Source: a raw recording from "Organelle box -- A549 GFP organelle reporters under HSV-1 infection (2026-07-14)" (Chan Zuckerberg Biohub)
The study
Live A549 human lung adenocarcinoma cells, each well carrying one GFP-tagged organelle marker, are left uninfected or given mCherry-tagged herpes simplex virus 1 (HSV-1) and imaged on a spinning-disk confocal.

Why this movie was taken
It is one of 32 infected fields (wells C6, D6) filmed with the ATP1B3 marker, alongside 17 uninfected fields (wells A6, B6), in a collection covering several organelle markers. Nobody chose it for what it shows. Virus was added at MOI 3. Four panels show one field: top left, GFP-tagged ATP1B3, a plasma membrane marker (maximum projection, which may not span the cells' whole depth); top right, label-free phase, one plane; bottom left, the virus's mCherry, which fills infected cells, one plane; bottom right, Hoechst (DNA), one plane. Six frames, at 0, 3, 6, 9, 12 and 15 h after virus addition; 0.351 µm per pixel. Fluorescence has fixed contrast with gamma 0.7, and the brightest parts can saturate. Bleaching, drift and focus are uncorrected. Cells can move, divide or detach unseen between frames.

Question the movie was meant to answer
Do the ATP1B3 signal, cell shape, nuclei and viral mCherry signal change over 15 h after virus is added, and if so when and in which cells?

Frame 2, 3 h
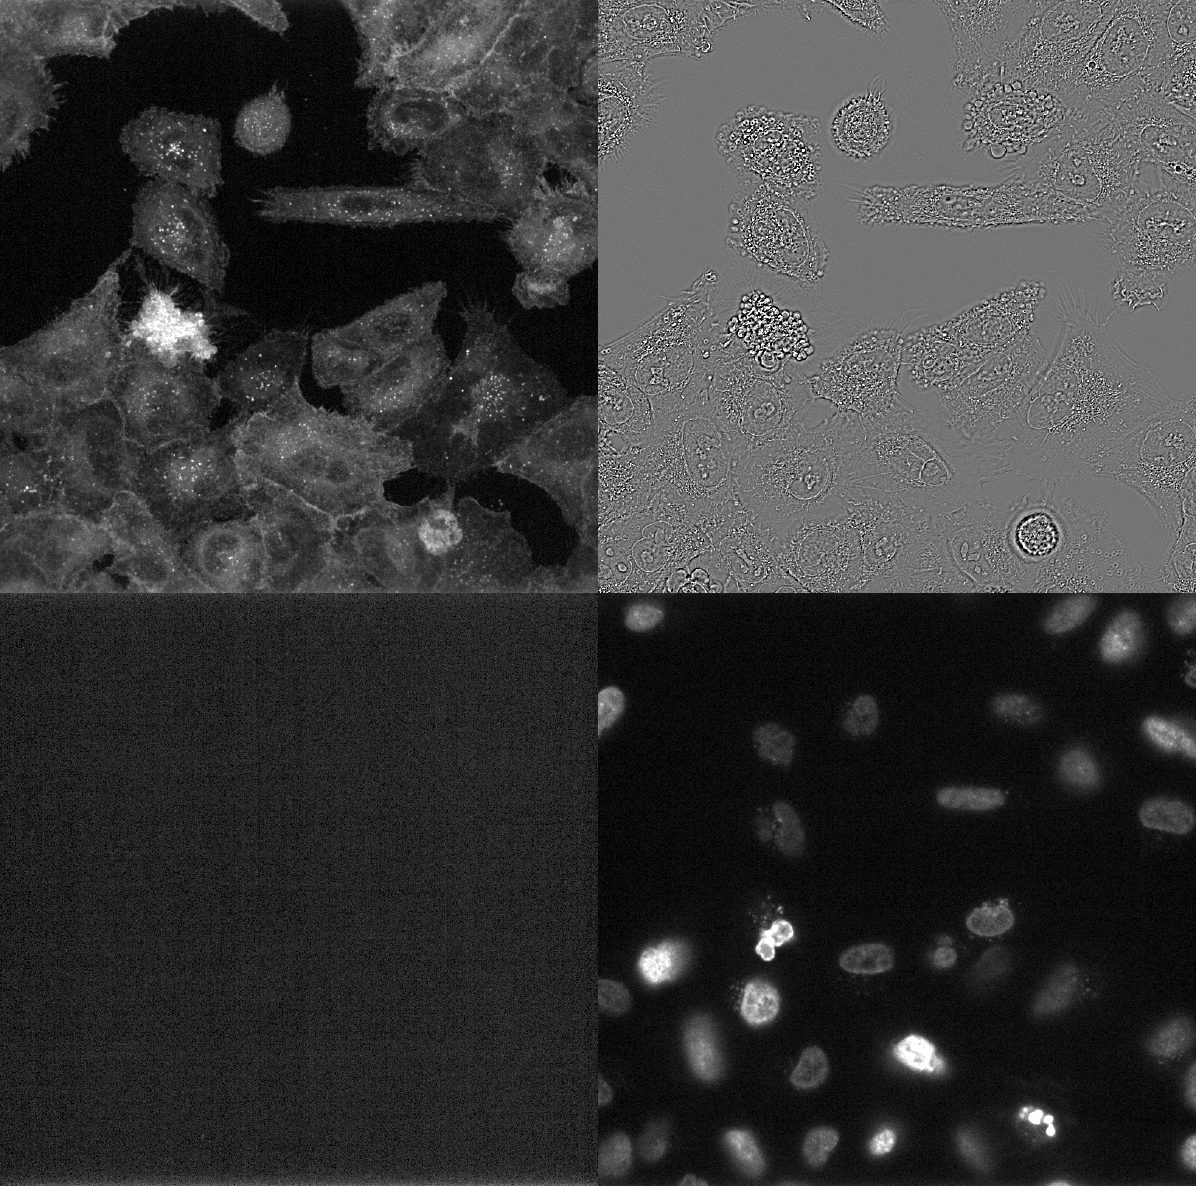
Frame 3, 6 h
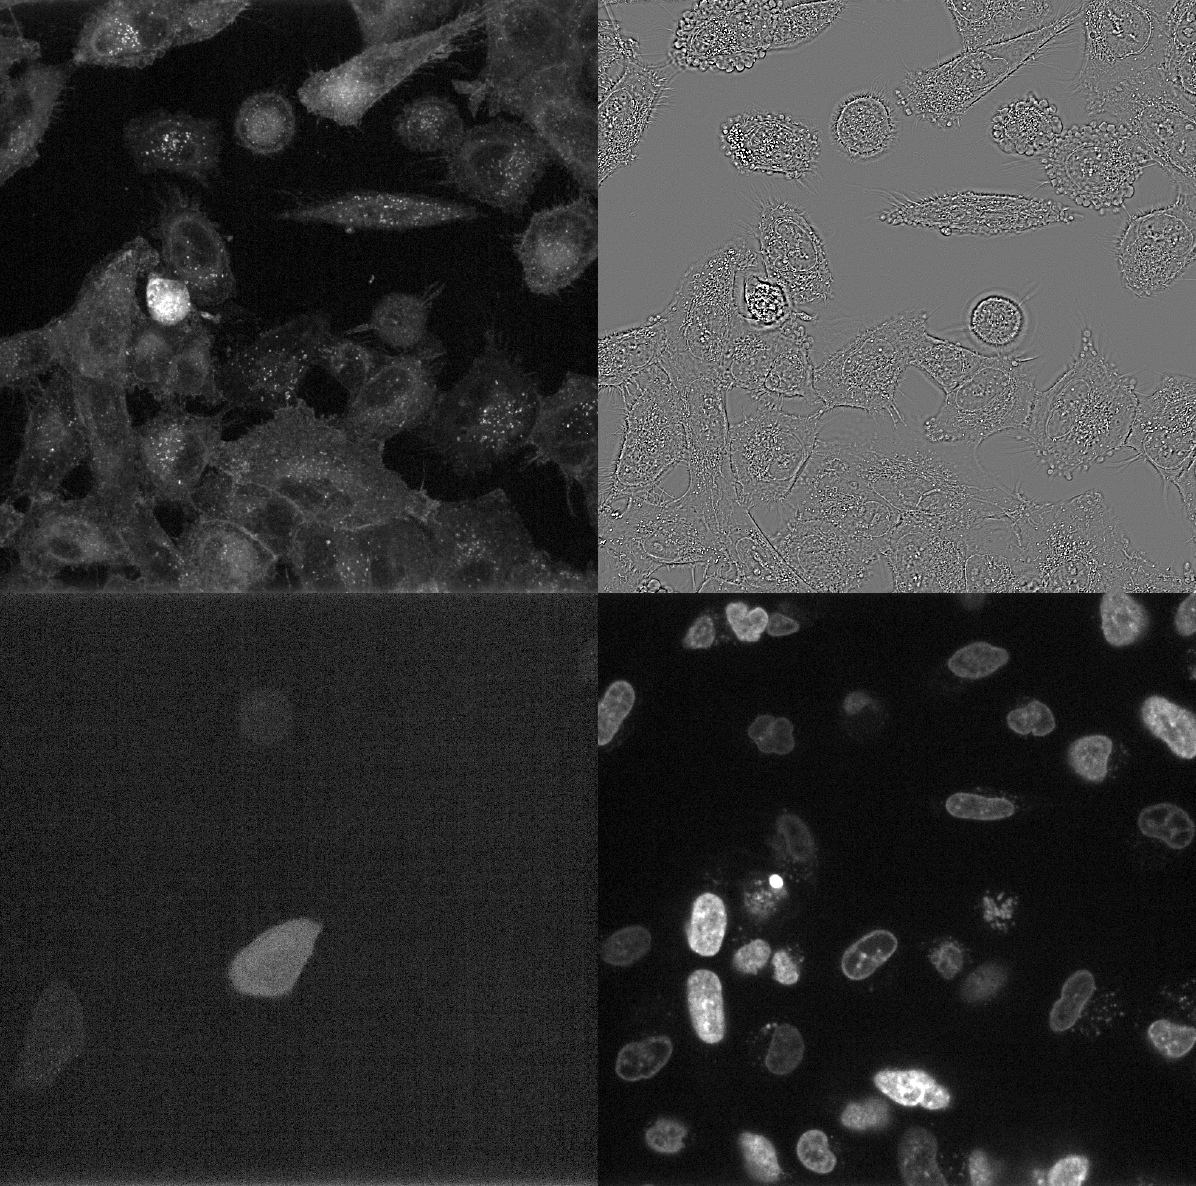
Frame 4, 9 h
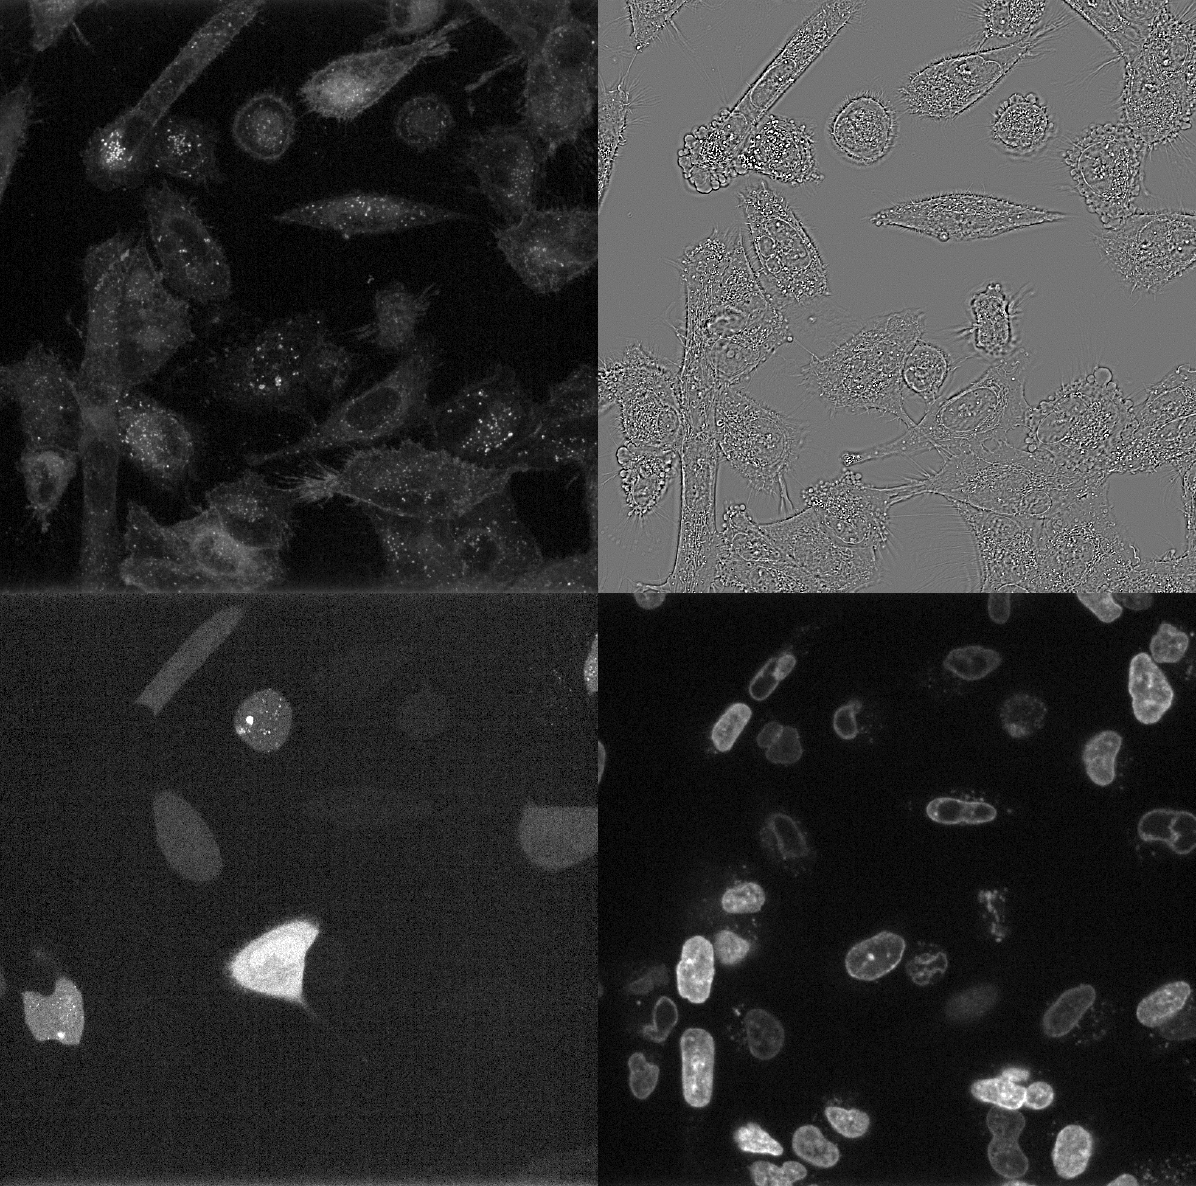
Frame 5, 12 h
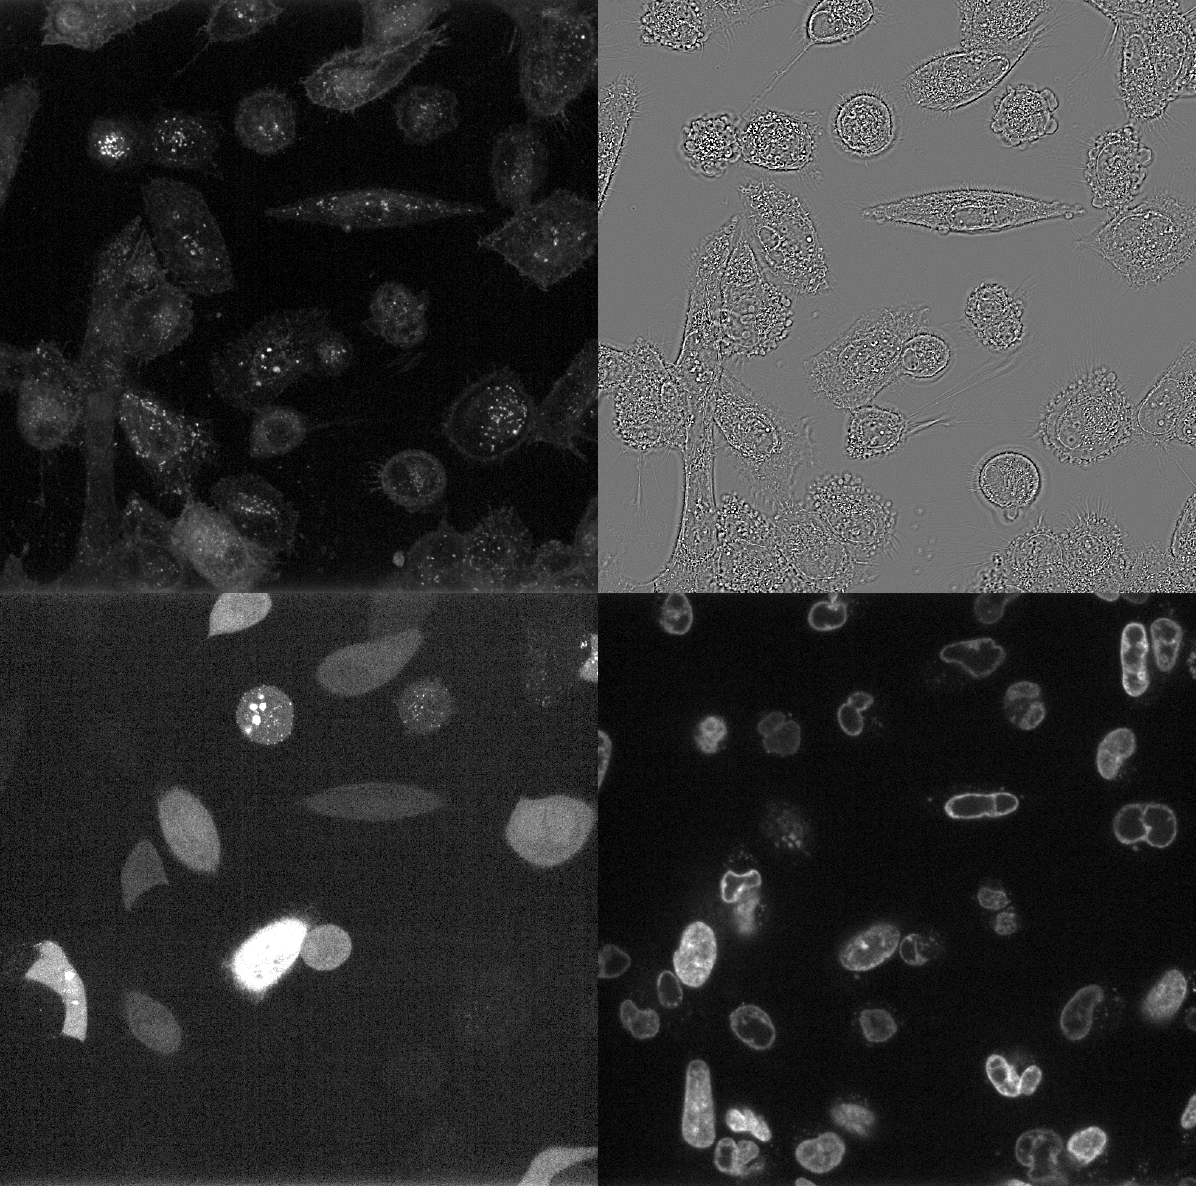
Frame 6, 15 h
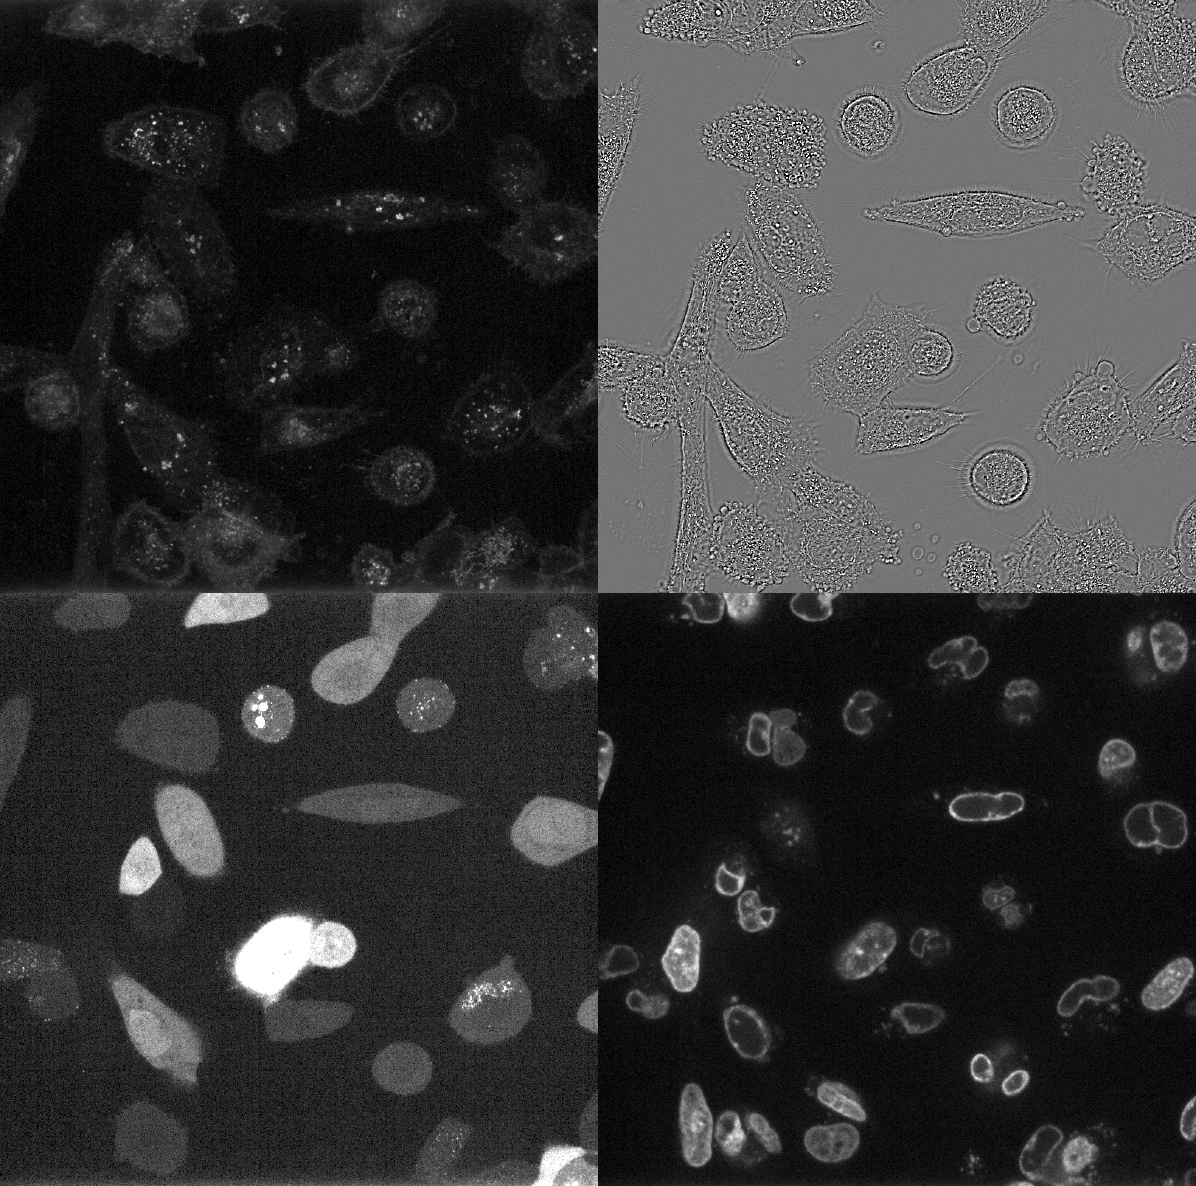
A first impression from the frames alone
Intranuclear mCherry bodies are set by something other than total reporter level. Seen: the lower-right cell has little or no detectable mCherry at 12 h, yet at 15 h it has a row of bright bodies along its hollowed, curved nucleus, over a modest diffuse signal. The upper rounded cell already has bodies at 9 h with moderate diffuse signal, and they grow and multiply by 12 h. Several cells with equal or stronger diffuse mCherry, such as the tall oval and spindle cells, stay smooth; the brightest cell is saturated and cannot be judged. Known: tagged HSV-1 capsid protein VP26 can form nuclear aggregates, but the tagged protein here is not stated. Inference: body formation may mark a separate state, such as late gene expression, aggregation of a fusion protein, condensation in replication compartments, or a different viral variant in the inoculum, rather than the end point of reporter accumulation.

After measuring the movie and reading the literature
Red dots in infected cells don't track redness
In four filmed fields, 23 of 78 measurable herpes-infected cells carried bright red dots at 15 h while 52 showed none, and how evenly red a cell was did not predict which; why is untested.

The tests that would settle the cause (identity of the mCherry-tagged protein, capsid staining, z-stacks, sequencing the stock) cannot be run here. What follows is a pattern in 78 cells.

Herpes simplex virus builds capsids in the nucleus, and a tag on capsid protein VP26 shows as nuclear dots and lumps, then cytoplasmic dots (PMC3432071). The record says only that the mCherry fills infected cells. The first reader saw bodies in some cells and not in others equally red.

That is confirmed. In the named lower-right cell faint dots emerge at 12 h, when diffuse signal barely exceeds background, and 13 lie inside its hollow nucleus at 15 h. Over four infected fields in two wells, 23 of 78 judgeable cells are punctate, 52 have no spots and 3 have one. Diffuse level does not separate them (p=0.41; rho 0.11, p=0.32), at four thresholds and in each field. Two uninfected fields gave one spot in 14 frames. Bodies from the named cell, added to smooth cells, are found in 40 of 40; at half brightness 30, at quarter only 4. Smooth cells thus lack bodies this bright, but dimmer ones are not excluded.

Several measurements narrow the claim. Punctate cells are commonest at intermediate level (17 of 45 against 6 of 39, p=0.028, post hoc), so I claim no monotonic rise rather than full independence. Only 94 of 186 spots lie in nuclear outlines (73 expected), so 'intranuclear' fits the named cell, not all bodies; hollow nuclei do hold most (69 of 106). Hollowing does not differ between the kinds (p=0.83), contrary to one of the reader's suggestions.

The kinds are mostly, not strictly, stable over 3-6 h. Of 19 smooth tracked cells, 18 stayed at zero and one gained one spot; two barely red cells became punctate; three punctate cells became too bright to judge. One bright D6_11 cell was smooth at 9 h and dotted at 12 h.

My inference is a capsid- or particle-associated fusion in the dotted cells, with two reporter forms in the inoculum as the leading cause at about 0.4. A single virus with a cell-state switch is close, at about 0.3, because diffuse levels match. The mCherry is one plane, so projection did not create the dots, though plane, size reduction and saturation can hide them. Known work covers the dots and aggregates (PMC3432071) and tagged stocks that lose fluorescence (PMC5977239). What remains is a caution: mean mCherry in these movies pools two appearances of infected cell.

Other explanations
1. One virus, cell-state switch (capsid assembly or labelling succeeds in some cells), about 0.3. For: same diffuse level; gains in faint cells and one bright cell. Against: smooth cells are as hollow, and 18 of 19 stay at zero while followed.
2. One fusion aggregating by chance, about 0.15. For: tagged VP26 aggregates are known; excess of dots in hollow nuclei (69 of 106). Against: dots start at near-background signal; no rise with level; half of all spots outside nuclear outlines.
3. Lysosomal or endosomal mCherry, about 0.05. For: many cytoplasmic dots. Against: 8 of 186 spots coincide with GFP puncta, 8.0 expected; GFP is a projection and not a lysosome marker, so this is weak.
4. Detection or optical artefact, about 0.1. For: quarter-brightness bodies mostly missed (4/40), one plane. Against: full-brightness bodies recovered in 40/40; hollow in-plane smooth nuclei exist (24).
Local spread: no clustering (7 of 23 nearest red neighbours punctate, 6.7 expected, p=0.51).

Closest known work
Nearest, PMC3432071 (opened, passages): tagged VP26 HSV-1 shows nuclear capsid dots, aggregates and cytoplasmic capsids; aggregates depend on tag, position, cell type and time, and only a share of nuclei have them at a given time (GFPVP26 in Vero: 25% at 6 h, 70% at 10 h). Same: appearance and a mixed population. Differs: known fusion, fixed cells. Left as new: only the count of dots against diffuse level and the short tracks in this reporter stock.
PMC5977239 (opened, passages): some fluorescent VP26 constructs reverted to non-fluorescent virus. Same: tagged stocks can become mixed. Differs: smooth cells here are red.
PMC12716837 (opened, passages): eYFP-VP26 puncta represent capsids or clusters in nucleus and cytoplasm; cells progress at different rates. No two-kind analysis in what I read.
Abstracts only: PMC6570482, PMC12153267, PMC7948757 (HSV-1 cell-to-cell differences and staged reporters), PMC5977213 (coloured HSV-1 recombinants).

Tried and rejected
Noise: rejected by uninfected fields. Masking by diffuse signal: rejected for bodies as bright as the named cell's up to grey 176; not rejected for bodies a quarter as bright. Threshold choice: level result holds at four thresholds. Later stage as cause: hollowing, GFP (p=0.17) and nuclear area (p=0.64) do not differ. Clustering: none. Exclusively intranuclear bodies: rejected. Projection or excerpting: mCherry and Hoechst are single planes, so projection cannot create or place the dots; size reduction and gamma may merge or hide small dots and saturation hides them, and one plane may miss dots. Automatic segmentation merged cells, so seeds and tracks were placed by eye; two seeds too small to score. Fields of a well are not independent.

